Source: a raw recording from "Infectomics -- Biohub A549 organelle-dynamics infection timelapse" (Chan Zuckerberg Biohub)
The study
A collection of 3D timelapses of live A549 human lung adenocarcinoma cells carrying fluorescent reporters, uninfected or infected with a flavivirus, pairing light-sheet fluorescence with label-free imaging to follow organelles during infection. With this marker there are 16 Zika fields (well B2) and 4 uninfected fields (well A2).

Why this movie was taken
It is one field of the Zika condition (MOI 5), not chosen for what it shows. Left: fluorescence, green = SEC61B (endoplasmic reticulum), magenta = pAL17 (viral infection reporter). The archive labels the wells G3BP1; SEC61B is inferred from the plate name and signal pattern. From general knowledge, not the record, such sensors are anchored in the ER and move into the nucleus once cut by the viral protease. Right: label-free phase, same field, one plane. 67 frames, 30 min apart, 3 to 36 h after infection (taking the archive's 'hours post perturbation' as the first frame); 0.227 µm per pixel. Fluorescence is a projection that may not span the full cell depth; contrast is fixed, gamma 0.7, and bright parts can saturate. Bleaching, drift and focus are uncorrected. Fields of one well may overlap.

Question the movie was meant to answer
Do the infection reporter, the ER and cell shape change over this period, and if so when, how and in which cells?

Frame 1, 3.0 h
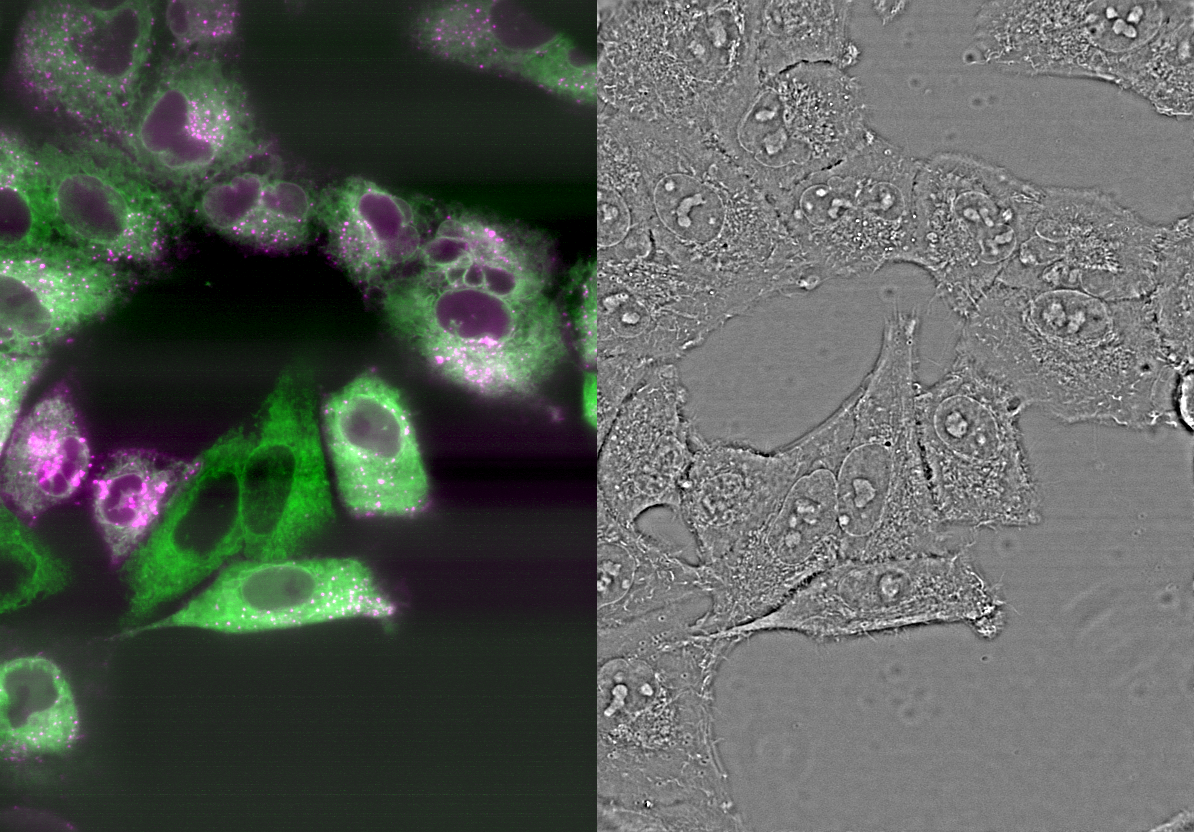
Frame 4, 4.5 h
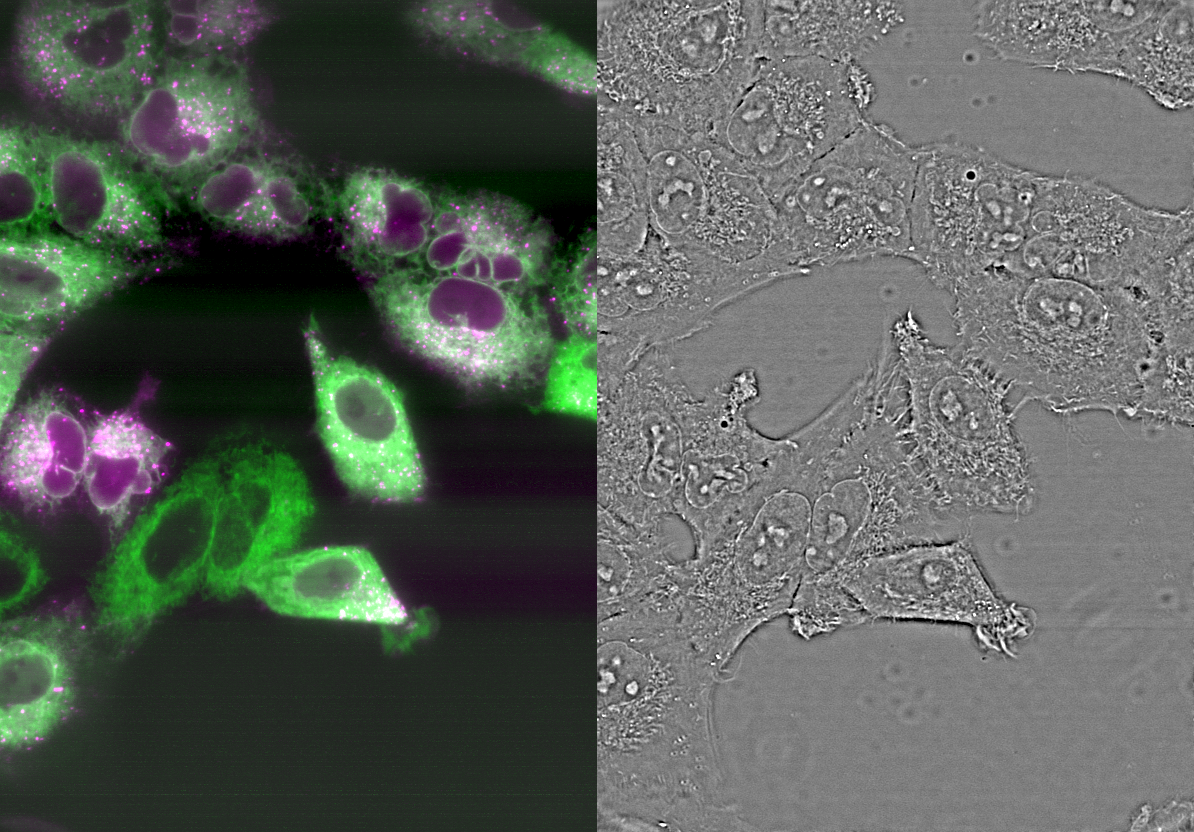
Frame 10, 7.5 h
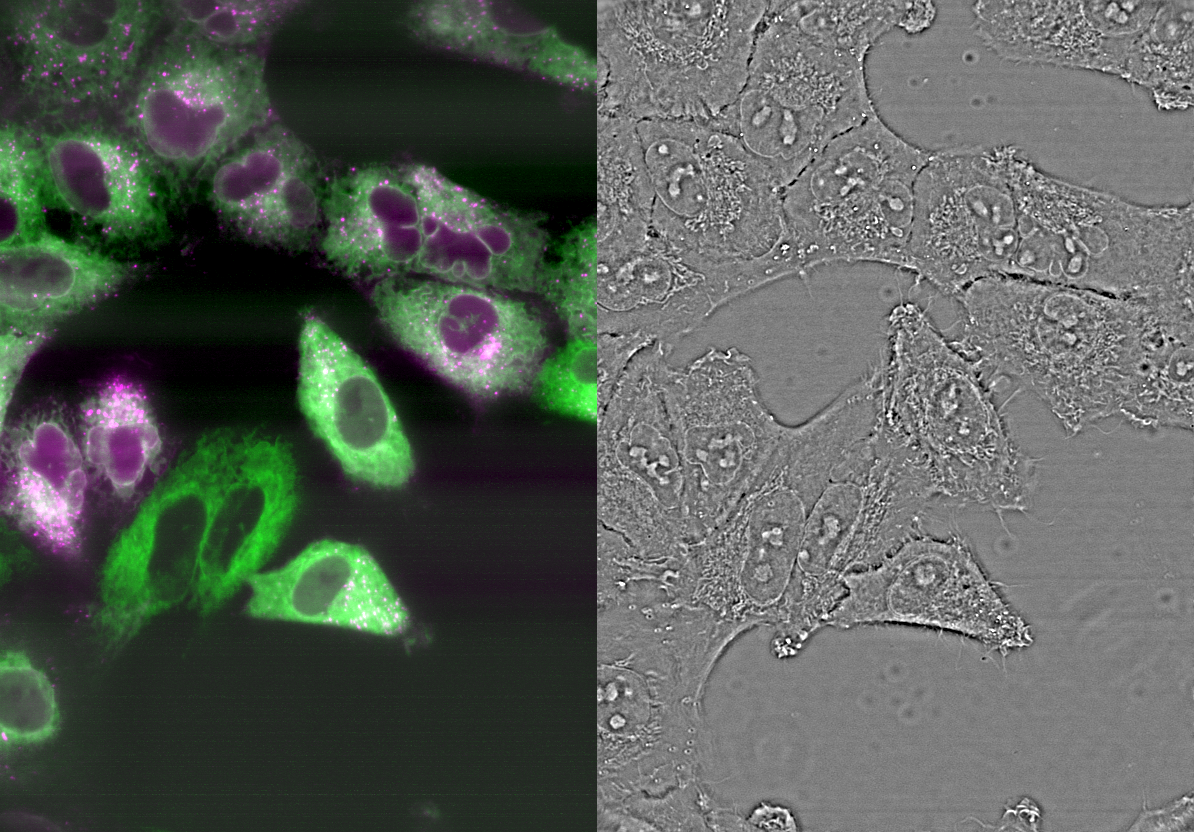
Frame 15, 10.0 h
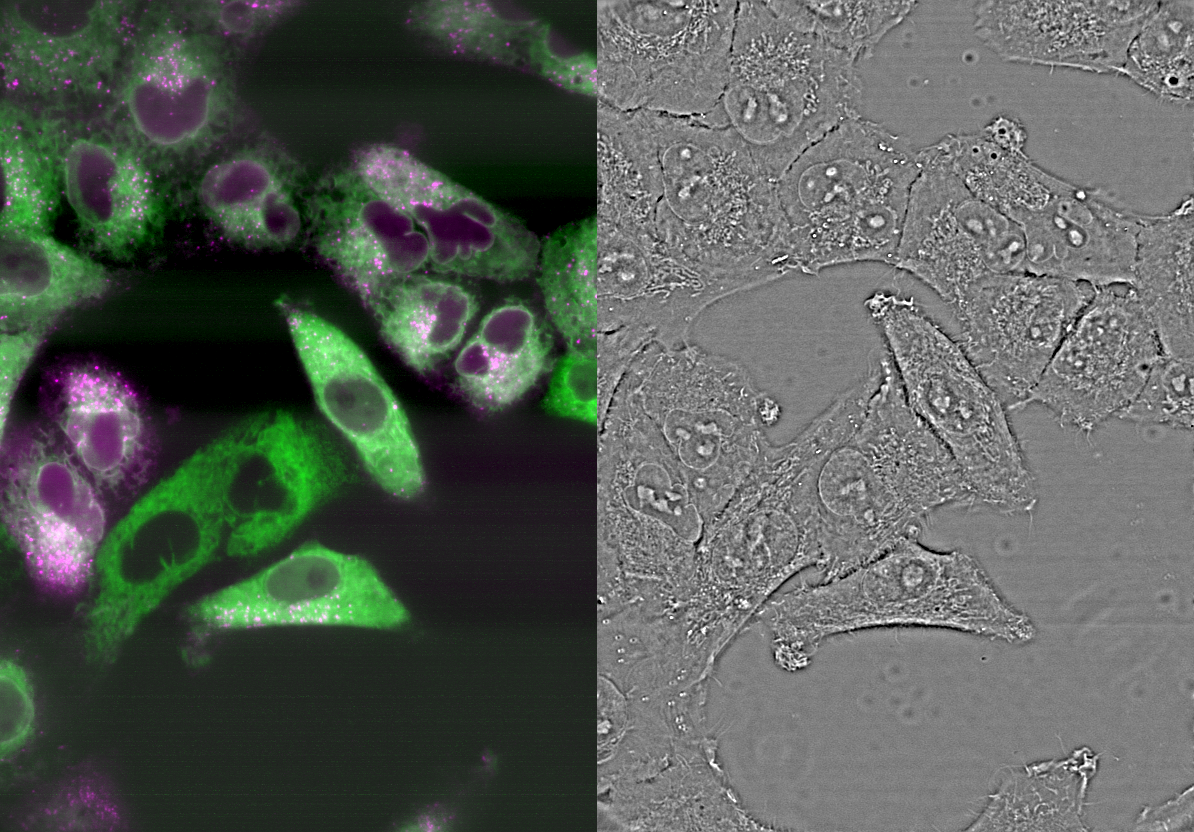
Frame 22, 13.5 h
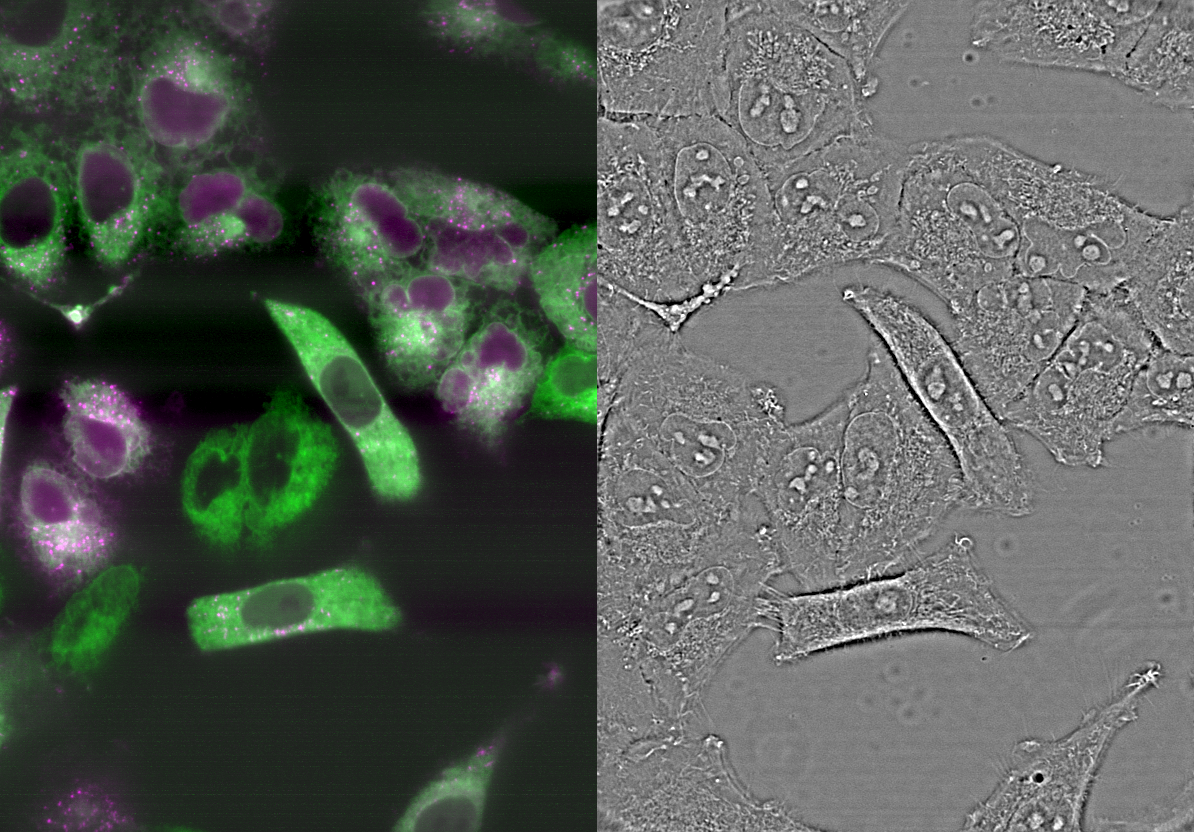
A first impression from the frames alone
Two equally reporter-rich neighbours split reciprocally: one moves reporter from cytoplasm to nucleus, the other keeps it at the ER. Seen: both start with strong cytoplasmic reporter and similar nuclear signal. In one, cytoplasmic puncta thin out, its ER patch becomes almost free of reporter by about 22 h and its nucleus brightens strongly. In the other, the nucleus dims and reporter stays in the ER cap and nuclear envelope to 36 h. Inference: loss at the ER with gain in the nucleus is what cleavage of a finite tethered pool should give, and is better evidence than nuclear brightness alone. The neighbour acts as a sensor-expressing internal comparison at MOI 5, perhaps uninfected, late or restricting the virus.

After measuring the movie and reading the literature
Two neighbours report Zika infection 15 hours apart
In one pair of touching cells with similar amounts of an infection sensor, one moves the sensor from the endoplasmic reticulum to the nucleus from about 18 hours, and its neighbour, which seemed not to respond, begins the same changes at about 33 hours, so it is probably late; why it is late was not tested.

What is missing comes first. Nothing here tests viral protease directly, nothing tests why one cell is late, and the finite-pool test came out against a simple closed pool. The timing claim rests on one pair of cells.

Two touching cells at the left margin start with similar sensor levels. In the left cell a compact one-sided ER patch appears between 17 and 18 h. The sensor then leaves that patch relative to SEC61B in the same pixels (1.15 at 17 h, 0.58 at 21 h, 0.45 by 27-33 h), and the nucleus rises from 238 to 642 by 30 h. Over the same hours the right nucleus dims and its ER ratio stays at 1.1-1.5. Opposite changes in adjoining cells are hard to get from bleaching, focus or shadows.

The first reader's statement that the right cell holds its sensor at the ER to 36 h is wrong. From about 33 h its ER gathers into a bright patch, the ratio there falls from 1.38 to 0.86, and its nucleus brightens from 159 (31 h) to 257. I tested whether cells simply do this late in the movie. All three changes together occurred in the right cell, in 0 of 21 uninfected cells and in 0 of 3 non-converting cells of infected fields; the left cell passes over its own 17-23 h. Single parts do occur in controls, the thresholds were set after seeing the cell, and its nucleus only regains its early level. I therefore put lateness at about 80%.

Projection could lay ER over a nucleus, and did so at 16-17 h. It does not explain the late rise, because green over the nucleus falls while reporter rises. The projection may miss part of the cell, so summed totals are unreliable: between 17 and 27.5 h nuclear gain (1036) exceeds cytoplasmic loss (598). Puncta thin in both cells and in uninfected fields, so they do not mark cleavage.

Population transfer appears in 3 of 3 infected fields and 0 of 2 uninfected, from one well each. In field_B_2_001000 one reporter-rich cell converts while another nearby keeps an ER ratio of 1.07-1.32 to 36 h, which makes it a better comparison cell.

The record has no paper. ER-to-nucleus transfer of such a sensor is published (PMC9640912), as is one-sided ER gathering in Zika-infected A549 (PMC13288479). What is left is one pair of neighbours about 15 h apart.

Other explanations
1. Right cell uninfected or durably restricting to 36 h (about 12%). For: no transfer for 30 h. Against: its three-part change, absent from 24 comparison cells.
2. Bleaching, focus or a light-sheet shadow produces the whole pattern (under 5%). For: ER reporter and puncta also fall in uninfected fields, and shadow bands exist; these probably explain part of the early dimming. Against: opposite changes in touching cells in the same frames, and a ratio taken in the same pixels.
3. The right cell's late change is rotation or piling up of ER (about 15%; overlaps with 1). Against: nuclear reporter rises while green over the nucleus falls from 52 to 29. One uninfected cell did show a brighter patch with lower R/G, but its nucleus dimmed.
4. Nuclear gain from newly made soluble reporter or altered nuclear transport, not cleavage (about 10%). For: nuclear gain exceeds cytoplasmic loss. Against: cap reporter is lost while SEC61B stays.
5. If late: slow first-round infection, interferon delay, or second-round infection. Untested and not separable here.

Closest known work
Nearest: PMC9640912 (FlavER; opened, passages read). Same: ER-tethered NLS reporter released by flavivirus protease, including Zika protease, live imaging with an ER marker, no translocation in mock cells or with inactive protease; onset about 8 h, half maximum about 14 h on average in dengue-infected U2OS. Differs: dengue, 20-h movies; no comparison of neighbours in the passages read. The text suggests Figure 7 shows the time series; not seen.
PMC13288479 (opened, passages read). Same: Zika and West Nile gather replication vesicles and modified ER on one side of the A549 nucleus, about 80% of Zika-infected cells by 24 h. Differs: fixed-cell staining in the passages read, no sensor.
PMC7290589 (abstract only): interferon strongly restricts Zika in A549; a possible cause of delay.
PMC5671993 (abstract only): onset of herpes simplex gene expression differs between cells by more than 3 h.
PMC5697845 (abstract only): dengue protease sensor with nuclear Cre.
Left as new: only the 15-h lag between two touching cells of similar sensor level, in one pair.

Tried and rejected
Summing reporter over whole-cell polygons to test a finite pool: totals drift, the left cell meets the frame edge late, and nuclear gain exceeds cytoplasmic loss. Puncta loss as a marker of cleavage: also in the neighbour and in uninfected fields. Fixed-disc cap values for the non-converter in field_B_2_001000 at 29-36 h missed the cap; replaced by a brightest-patch measure. Right-cell nuclear readings at 16-17 h: ER overlap. In a check control cells were hand-picked at two time points, and the 55-pixel search circle can include a neighbour's ER; one uninfected nucleus (217 to 45) may be a misplaced disc.

